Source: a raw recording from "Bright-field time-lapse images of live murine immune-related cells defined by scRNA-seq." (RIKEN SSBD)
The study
The depositors filmed single live mouse cells in bright field, then isolated each with an automated cell picker and assigned its type by single-cell RNA sequencing. One set covers three cell lines (T cell, leukemia, hematopoietic progenitor), apparently imaged as a mixture (inferred from the file name); the other covers primary blood CD4+ T, CD8+ T and B cells.

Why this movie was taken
It is one recording of many, made to pair the label-free appearance of single cells with a sequencing-defined type; it was not chosen for any event. This cell was typed as the T cell line. Greyscale transmitted light, Nikon Ti2-E inverted microscope, 20x objective, one focal plane. There is no reporter; brightness is optical contrast and depends on focus. 30 frames, 1 min apart, 0 to 29 min. The field is a 32 x 32 µm crop, enlarged 4x (bicubic) from 100 x 100 px, so 0.08 µm per pixel as shown but 0.32 µm as sampled; contrast is fixed. The crop appears re-centred on the cell in each frame (inferred), so travel across the dish cannot be read. No treatment or stimulus is recorded; medium, temperature and substrate are unknown.

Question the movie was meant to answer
What do the outline, size and internal texture of this cell look like in bright field, and do they change over 29 min?

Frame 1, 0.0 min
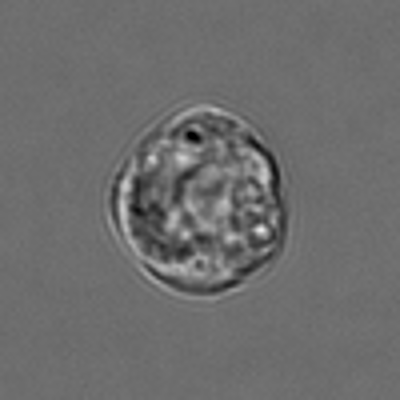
This is one mouse T-cell-line cell, resting on or just above the dish and seen only by how its parts bend light. Cultured T lines are usually proliferating blasts: a large nucleus with nucleoli, surrounded by cytoplasm packed with mitochondria, lysosomes, vesicles and sometimes lipid droplets. Beneath the membrane, an actomyosin cortex under tension rounds the cell up, while local actin assembly or weakening of the cortex pushes out ruffles, lobes or blebs. The recording tests how much of this outline and texture persists over 29 min without a recorded stimulus, so that appearance can be paired with the cell's sequenced identity.

At the start the cell is rounded but not perfectly spherical, about 14 by 15 µm, well above the 6-8 µm typical of resting mouse lymphocytes and consistent with a growing line. Its continuous, sharp border suggests an intact membrane, though bright field cannot prove viability. One flank carries a shallow indentation between two gentle bulges, so cortical tension or protrusion is probably uneven, but no uropod or broad lamellipod marks a migrating front and rear. The interior is coarsely granular, with a small, strongly refracting body near one margin, perhaps a lipid droplet or dense vesicle. A curved boundary near the centre may be part of the nuclear envelope. I see no cleavage furrow or metaphase plate, so division is not evident.

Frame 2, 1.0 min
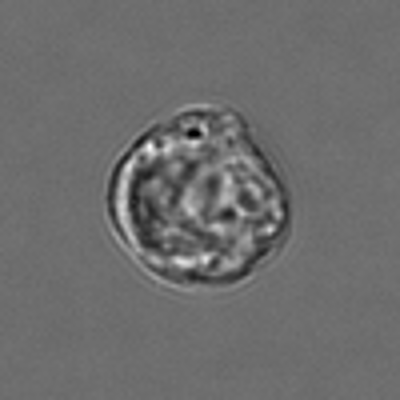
The cell is reshaping its edge, probably by reworking the cortex beneath it: within one minute the shallow indentation on its flank has disappeared, and that side is now a nearly straight edge between a low, broad lobe around the dense body and a blunt corner. A new small notch lies just beyond that corner. Height falls by only about half a micrometre and the projected area does not change, so the cell has probably redistributed its contents rather than lost volume. Cortical actin in other cells turns over within tens of seconds, so local changes in actomyosin tension and actin assembly could produce this. The lobe contains granules and the dense body, so it is not a clear, organelle-free bleb.

The dense body keeps its place near the margin, arguing against a large roll of the whole cell, though a small tilt is possible. Other granules have rearranged too much to follow individually, and the central curved boundary is less distinct; organelle movement or a focus shift could explain both. No stable front and rear is established.

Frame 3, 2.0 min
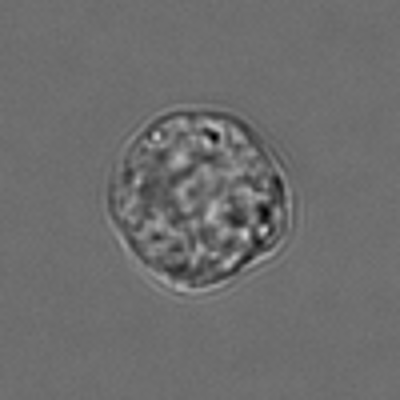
The cell is rounding up again, mainly because the margin beside the lobe fills out: the tip of the lobe around the dense body stays where it was, while the shoulder next to it moves out by about 0.7 µm, so lobe and shoulder now form one smoother arc. The straight flank bows slightly outward, and the notch beyond the blunt corner has flattened into a shallow edge. The cell is still about 14.5 µm across, so it has probably reshaped without a measurable change in volume. Cytoplasm pushed into the slack shoulder as cortical tension evened out would explain this, with little need for the lobe to be pulled back. Either way, the lobe has not become a committed leading edge.

The dense body has shifted about 1.5 µm along the margin toward the flattened flank. Organelle transport, cytoplasm flowing within the lobe, or a small roll of the cell could each do this, so its position no longer argues strongly against rotation. Dark and bright granules now stand out near the corner, while the smooth crescent on the opposite side has given way to granular texture. A tilt or focus change could produce both, so new organelles need not have formed.

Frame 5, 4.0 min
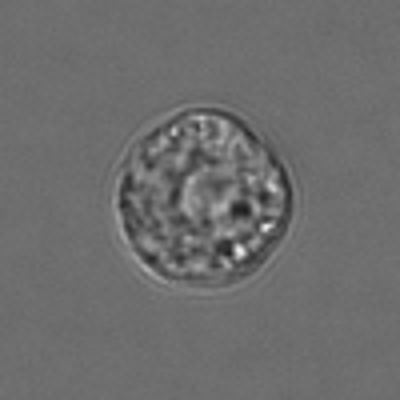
The cell continues to round up, presumably because its actomyosin cortex is evening out tension. The shallow edge beyond the blunt corner has filled into a convex arc, while the shoulder on the opposite side has flattened slightly. The cell is still about 14 µm across, and the bulges keep shifting without building a lasting front.

Inside, a dark round body about 1-1.5 µm wide has held its place for two minutes, as it would if it were a vesicle or droplet moving little relative to the cell centre. That argues against a large roll of the cell in this interval. At 3 min a larger, ring-edged bright body lay beside it under the membrane, but only smaller granules remain there at 4 min. A vacuole or droplet passing through focus is likelier than rapid formation and loss.

A curved boundary is again clear near the centre, but it encloses only about 4 µm, small for a whole blast nucleus. It could equally be a nucleolus or nuclear fold, so my nuclear-envelope reading is uncertain.

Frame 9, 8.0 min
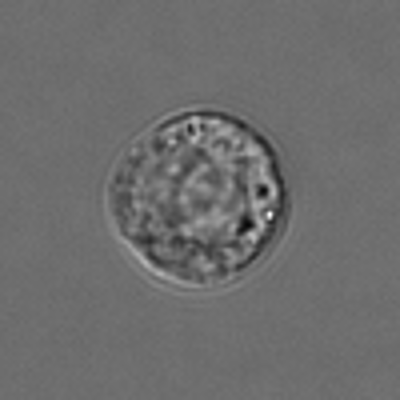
The cell keeps its size, about 14 µm across, while local patches of its edge keep shifting, as expected if cortical tension and actin assembly fluctuate without polarising the cell. A shoulder beside the dark bodies sharpens at 5 min and is smoothed away over the next two minutes. By 8 min the opposite flank carries a broad, faint-edged lobe, about 0.5 µm further out than a minute before and ending in a shallow notch. The lobe contains granules, so it is not a clear bleb, and it is too recent to call a front.

The dark body moves about 1.4 µm, partly outward (nearly 1 µm) and partly around the cell by some 15°. A small bright body at the nearby margin moves about 10° the opposite way, so separate organelle transport, local flow or tilt fits better than a roll of the whole cell. A second dark body stands out nearer the membrane at 5 min; the changing shape and contrast of both partly reflect focus.

The central boundary closes into a ring about 4 µm wide at 6-7 min, then fades at 8 min. Its repeated return favours a lasting structure, probably a large nucleolus or nuclear fold rather than the whole nucleus.

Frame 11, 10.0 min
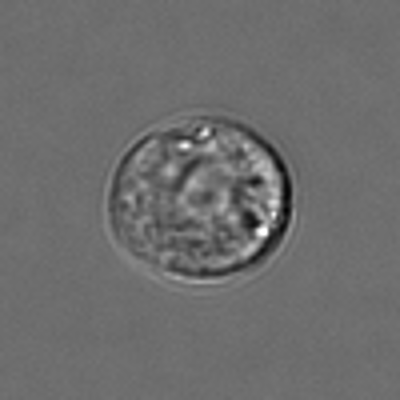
The cell's latest lobe merges into a smooth outline, but without visibly being pulled in. At 9 min it still bulges, with a small break in the outline at each end; by 10 min the breaks are gone and its flank is one sharp-edged arc. That flank lies as far from the cell centre as before, within about 0.3 µm, and its rim has switched from bright to dark, so the change reflects a filled-out outline together with focus or tilt rather than a measured contraction. The lobe did not advance into a leading front either. The cell is now slightly oval, about 14.5 by 13 µm, longest along the lobe's axis. Reshaping or tilt could do this, and one focal plane cannot show whether volume changed.

A shallow crease or overlapping fold now runs beneath the membrane where the lobe's upper end met the cell body. Two strongly refracting bodies lie beside it, probably droplets or vesicles already faintly present at 8 min.

The contents turn together in the last minute: the two dark bodies and the bright bodies on their flank shift about 0.5-1.3 µm the same way around the cell, roughly 10°. A slight roll of a loosely attached cell or a turn of the cytoplasm inside the cortex would do this. The central curved boundary is distinct again and now borders a pale ring with a dark centre. Its return supports a lasting structure, but not whether it is a nucleolus or a nuclear fold.

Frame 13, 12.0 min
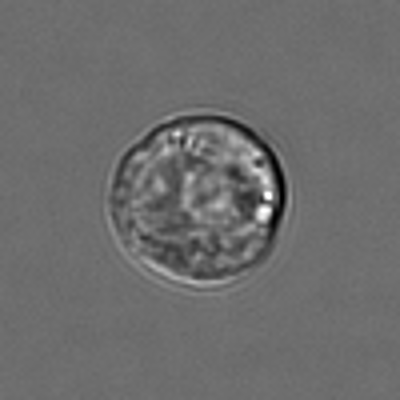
The cell rounds up once more while its contents turn together. It goes from about 14.5 by 13 µm to nearly 14 µm in both directions, probably as cortical tension evens out again. The surface stays uneven: the crease has gone, leaving a shallow dent a little further round the margin, and a new slight notch sits beside the bright bodies on the dense-body flank.

Those two bodies and the lower dark one have shifted 1-2 µm along that flank, while a pale granule on the opposite side has moved the other way. This pattern fits a turn of about 10-20° in the image plane. The whole cell may have rolled slightly, as a weakly attached cell can, or its cytoplasm may have turned inside the cortex. Separate transport of each organelle would less readily give matching directions.

The central ring persists with a blurrier border. A faint wider arc beyond it may be the nuclear edge, which would favour a nucleolus, but it is too indistinct to rely on.

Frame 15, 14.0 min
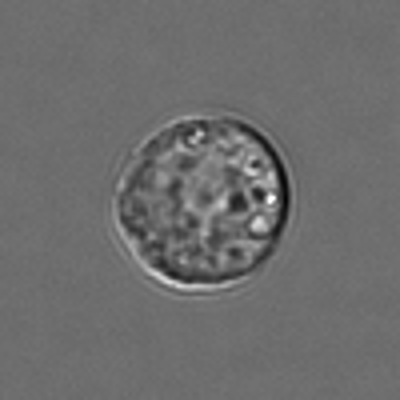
The cell smooths its outline, then reshapes another patch of it, consistent with local changes in cortical tension. The dent and the notch beside the bright bodies are gone by 13 min, leaving an almost circular cell. By 14 min the flank where the dent had been is a straighter edge ending in a blunt corner. The cell stays near 14 µm across and still forms no lasting front.

The shared turn of the contents has stopped. The larger bright body moves about 0.5 µm inward from the margin and then about 0.7 µm back along it, opposite to its earlier path, while its smaller neighbour creeps slightly onward, so the gap between them widens. The contents as a whole turn by no more than a few degrees, first backward and then forward. The turning was therefore a short episode rather than a steady spin, and cytoplasm shifting locally, separate organelle transport or a small tilt better explains these two minutes.

The two dark bodies, blurred together at 13 min, are separate again at 14 min. Focus probably explains this and the coarser spotting better than fusion, splitting or new organelles. The central ring fades, leaving a pale patch with a dark centre.

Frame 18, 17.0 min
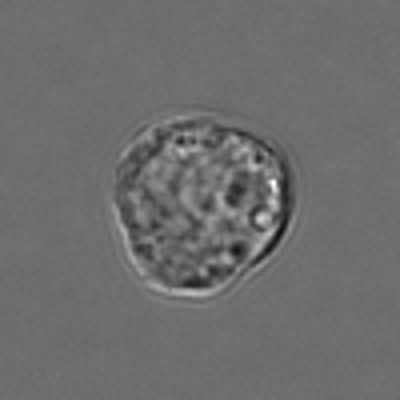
The cell's shape becomes more uneven, probably because cortical tension and actin assembly now differ between neighbouring patches. The straight flank below the blunt corner lasts through all three minutes and has a shallow notch by 17 min. On the other side, the edge just beyond the larger bright body starts to flatten at 16 min and is slightly concave by 17 min, leaving a rounded lobe between the two flattened flanks. The lobe contains granules, so it is not a clear bleb, and it is too new to call a front. The cell remains about 14 µm across.

The contents creep slowly in the same sense as the turn at 10-12 min: both bright bodies, the lower dark granule and the granule cluster under the upper margin each move on by about 7-10° over the three minutes, roughly 0.7-1 µm. Because bodies on different sides share it, a slow roll or cytoplasmic turn is likelier than separate transport, but it is far slower than the earlier turn, so most of the shape change must be local. A second bright spot beside the smaller body at 16 min may simply have come into focus. The upper granule cluster switches from bright to dark, probably through focus. The central curved boundary returns, supporting a lasting structure.

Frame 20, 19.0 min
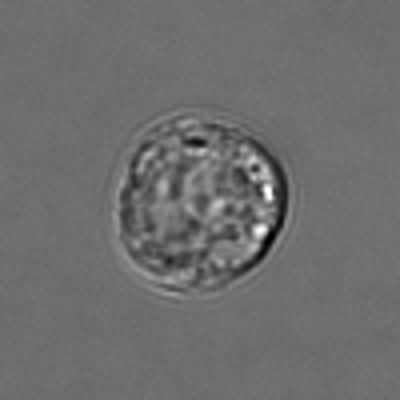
The cell evens out its surface again, mainly by drawing in the lobe that stood between its two flattened flanks: the lobe's margin moves in by about 0.5 µm by 18 min, most likely as cortical tension rebalances. The straight flank on one side hardly moves and the dent on the other fills only slightly, but without the lobe between them they no longer stand out. This was another brief fluctuation, not a front. The cell stays near 14 µm across. By 19 min a small notch appears on the far flank, with a dark inner contour beneath a fainter outer edge; this could be a shallow membrane fold or a lobe slightly out of focus.

The contents turn back on themselves. Both bright bodies, a dark granule near them and the dark granules under the upper margin slide about 0.5-1.3 µm around the cell against the sense of the earlier turns, and between 18 and 19 min the interior as a whole swings back by about 8°. A loosely attached cell rocking on the dish, or cytoplasm recoiling inside the cortex, would do this. The deeper dark body, if it is the same one throughout, instead shifts the other way and outward, so tilt probably contributes. The dark granules at the upper margin become one bar, possibly by overlap or focus. The pale central arc persists.

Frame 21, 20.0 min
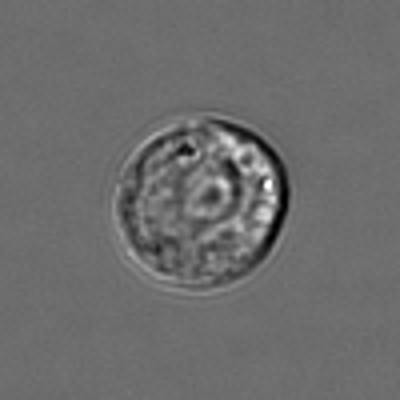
The cell's contents swing forward again while its outline evens out. The dark bar under the upper margin, the ringed dark granule and both bright bodies all move about 0.6-1.5 µm the same way around the cell, roughly 6-14°, which reverses the previous minute's backward turn and restores the sense seen at 10-12 min. The deeper dark body now shares that direction. A slight roll of a weakly attached cell, or cytoplasm turning within its cortex, explains this better than separate transport, and the back-and-forth looks more like rocking than like steady, motor-driven circulation. The lower bright body also dims and spreads, probably leaving focus.

The cell stays about 14 µm across, and the far-flank notch is smoothed away, as expected if cortical tension rebalances, though a faint double contour remains there.

The central ring is the clearest in several minutes: a dark core inside a pale ring with a dark rim, about 4-5 µm overall. A large nucleolus remains plausible, but the nuclear edge is still not certain.

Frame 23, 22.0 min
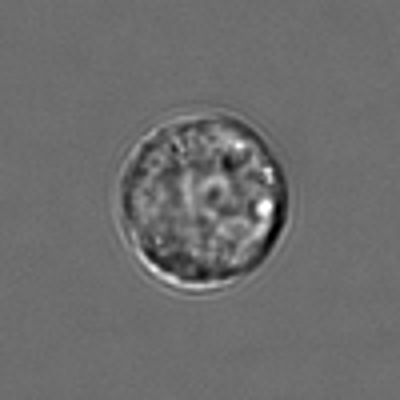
The cell still reshapes its edge without polarising. At 21 min it forms a blunt corner beside the bright bodies and a tiny notch on the opposite flank, but by 22 min both have mostly smoothed away, again within about a minute. It remains roughly 13.5 µm across, so a large volume change is not evident. Local changes in cortical tension are the likeliest cause.

The upper bright body, the ringed granule and the upper dark bar each shift about 0.3-0.7 µm in a shared sense by 21 min, with little turn of the contents as a whole. The deeper dark body moves outward and comes back, so rigid rolling does not explain everything. The lower bright body regains its brightness almost in place, supporting a focus change rather than loss at 20 min.

The central dark core holds within about 0.3 µm, while its pale ring shrinks from about 4 to 2.5 µm and the dark rim fades. My 4-5 µm size therefore probably depends on focus; a nucleolus remains plausible, and the pale band now beside it may be a nuclear fold.

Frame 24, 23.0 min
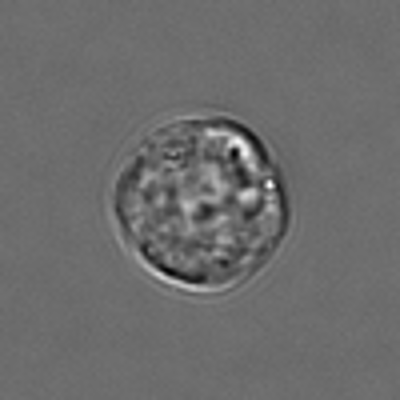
The cell reshapes several patches of its edge at once, probably through uneven cortical tension, and its contents rearrange more than in the preceding minutes. A broad shoulder forms beside the upper dark body, ending in a shallow notch near the small bright body. The opposite flank draws out into a blunt corner, and the margin below the bright bodies straightens. Width rises by only about half a micrometre and the projected area barely changes, so a slight tilt or reshaping is as plausible as swelling.

Inside the shoulder, a bright crescent replaces the separate upper bright spot, perhaps cytoplasm or a membrane fold bending light beneath the raised edge. The larger bright body, if it is the same one, lies about 1.5 µm further inward, dimmer and broader, while the small one and the dark body shift about 1 µm or less. Unequal movement argues against a simple in-plane turn; tilt in depth, local flow and focus could combine.

The central ring has broken up and its dark core cannot be followed confidently, so a nucleolus remains unproven.

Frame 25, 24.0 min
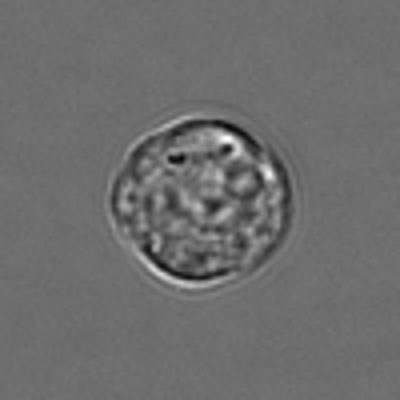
The cell reshapes its edge on several sides at once, becoming slightly oval. It widens by about 0.5 µm while shortening by roughly 0.7 µm, so redistribution of its contents or a tilt is likelier than swelling. The flank opposite the bright bodies breaks into shallow scallops with a low, granule-containing lobe, while the shoulder by the upper dark body remains and ends in a small step. Uneven cortical tension probably explains this; no single front dominates.

Most of the contents turn together by about 10°, in the same sense as at 10-12 and 20 min. The upper dark body and small bright body move about 0.7-0.8 µm around the margin, the larger pale body about 1 µm, and the texture at every depth from centre to margin shifts with them. A slight roll, or the cytoplasm and nucleus turning together, therefore fits better than separate transport. The dark granule under the upper margin seems to stay put, but it was too faint a minute earlier to place well; it now darkens sharply, probably through focus.

The larger pale body has an almost complete dark rim, about 2.5-3 µm across, resembling a vacuole or large vesicle, though focus could enlarge it. A central dark patch persists within about 1 µm, so the core may not have been lost at 23 min.

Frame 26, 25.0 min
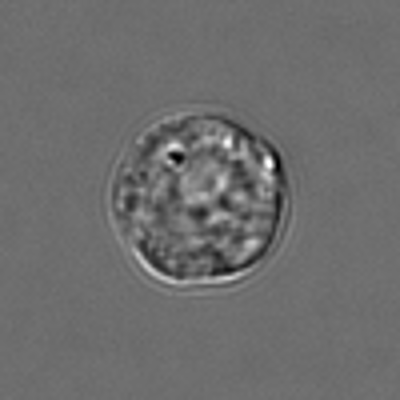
The cell rounds up again, probably as cortical tension evens out. It narrows from about 14.4 to 14 µm and lengthens from about 13 to 13.5 µm, so reshaping or a slight tilt is likelier than a volume change. The scalloped flank and its low lobe merge into a smooth arc, making the lobe another brief fluctuation, although that margin is now faint and may be out of focus. The opposite flank instead forms a blunt corner beside the small bright body, with a shallow notch next to it, too new to call a front.

The dark granule under the upper margin stays within about 0.3 µm, while the small bright body shifts about 0.8 µm toward the corner. This argues against a whole-cell turn and fits local cortical or cytoplasmic movement.

The larger pale body loses its dark rim, weakening my vacuole reading; focus probably helped create that ring. Near the centre, a pale round area about 4 µm wide now borders two dark patches, so I cannot tell which, if either, is the earlier core.

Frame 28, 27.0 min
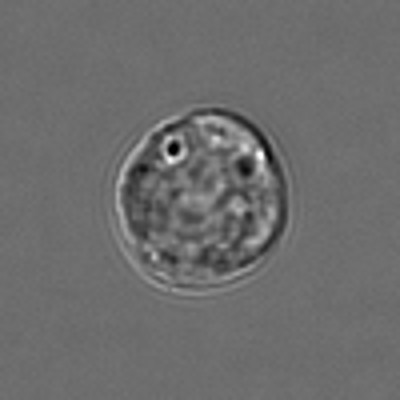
The cell rounds up, then deforms again, so its edge is still fluctuating without settling on a front. The blunt corner beside the small bright body is gone by 26 min. By 27 min the flank beside the dark granule has straightened, ending in a small step, while the opposite margin looks swollen. Over the two minutes the cell lengthens by about 0.5 µm and narrows by about as much, keeping the same projected area; reshaping or tilt is likelier than growth. The swollen margin holds a faint strip about 1 µm wide with few granules, unlike the earlier lobes, so a shallow bleb or thin ruffle is possible.

The dark granule nearly vanishes at 26 min and returns sharply ringed, about 0.7 µm further outward. The upper bright spot briefly gains a dark core, so focus is probably shifting. The dark body now beside the small bright body was probably a fainter patch a minute earlier.

Of the two central dark patches, the one nearer the middle stays within about 0.8 µm but has become faint, making it only a tentative candidate for the earlier core.

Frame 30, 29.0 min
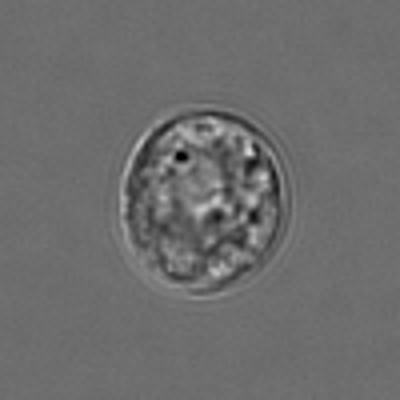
The cell ends the recording still reshaping its edge without polarising. The straight flank beside the dark granule and its end step are gone by 28 min, probably as cortical tension evened out. The swollen margin gains a firm edge and pale granular contents at 28 min, weakening my clear-bleb reading; by 29 min it shows a dark inner contour inside a faint rim, like a thin fold or an out-of-focus lobe. The cell is now oval, about 13 by 15 µm.

The dark granule moves about 0.8 µm inward in the first minute and then stays, while the dark body near the small bright one shifts about 0.5 µm or less. Local flow or tilt fits better than a whole-cell turn. The central patch I favoured at 27 min cannot be followed: the dark core now visible lies nearly 2 µm away, so its identity stays open.

Over 29 min, size stays roughly steady, lobes and notches mostly last one to three minutes, and no lasting front or division appears; texture varies, partly through focus. The slower trend is a net turn: the small bright body at the margin, if it is one body throughout, has moved about 65° around the cell since 5 min, mostly in one sense, in steps and with brief reversals. A loosely held cell rolling on the dish, or cytoplasm drifting inside the cortex, could carry it.

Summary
This T-line cell probably holds itself round through tension in its actomyosin cortex. Uneven tension and local actin assembly would explain why parts of its edge keep bulging or flattening before the cell rounds up again. An indentation vanished within the first minute. A broad granular lobe present at 8-9 min merged into the outline by 10 min, without its flank measurably moving in. A straight flank lasted from 14 to 17 min, and the lobe beside it drew in by about 0.5 µm at 18 min. A shoulder, corners and scallops followed at 23-25 min, and the margin opposite a newly straightened flank looked swollen at 27-28 min. None became a lasting front, and I saw no division.

The contents also turned, mostly in one sense. The clearest turns came at 9-12 min (about 25°), 19-20 min (about 14°) and 23-24 min (about 10°); at 18-19 min the contents swung back by about 8°, and at 12-14 min they hardly turned. One bright body at the margin, if followed correctly, went about 65° around the cell between 5 and 29 min. Single bodies also moved on their own, so rolling, cytoplasmic flow and separate organelle transport may all contribute. A central ring or dark core came and went, perhaps a nucleolus, but was not traceable to the end. Actin, tension and adhesion were not measured.

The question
The movie answers this partly. The outline is clear: a rounded, unpolarised cell, about 14 by 15 µm at 0 min and 13 by 15 µm at 29 min, staying mostly 13-15 µm across. The projected area varies by only a few per cent, with no trend, though one focal plane cannot give volume. The outline changes from minute to minute, as the lobed, dented cell at 17 min shows beside the smoother oval at 29 min, but the changes are small: the edge departs from a circle by about 0.2-0.4 µm on average, close to one sampled pixel. The texture stays coarsely granular, with a few strongly refracting bodies, but its pattern differs at 0, 8, 17, 23 and 29 min. Turning, focus and tilt all change it, so organelle change cannot be isolated. One cell cannot define a T-line appearance.

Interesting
1. The cell makes and loses granule-containing lobes without polarising (8-10, 16-18, 24-25 min). This could be cortical fluctuation below the threshold for migration. I am confident of the shape changes, less so of the cause. In Arp3-depleted T cells, blebs expand in about 19 s and retract in about 32 s (PMC7028084), so one frame a minute could miss whole blebs. Film an F-actin reporter every few seconds, with and without myosin or Arp2/3 inhibition; compare cells on ICAM-1.

2. The contents turn in episodes (9-12, 19-20, 23-24 min) with a brief reversal at 18-19 min and a net drift of about 65°. A loosely attached cell may roll and rock, or cytoplasm may turn inside the cortex. In detached Dictyostelium, cortical actin and myosin flow while particles on the surface stay put (PMC12849310), so the two can be told apart. My confidence is moderate for the shared motion and low for its cause. Track surface-bound beads and labelled mitochondria together in fast z-stacks: rolling should carry both.

3. The central ring recurs and its apparent size changes (6-7, 10, 20-22 min). It could be a large nucleolus, expected in a growing blast, or a nuclear fold. Another T-line cell from this set shows a similar round body about 4 µm wide, at times well off centre, which argues against a lens effect of a round cell. My confidence is low. A DNA dye with a nucleolar marker, imaged in z beside bright field, would decide.

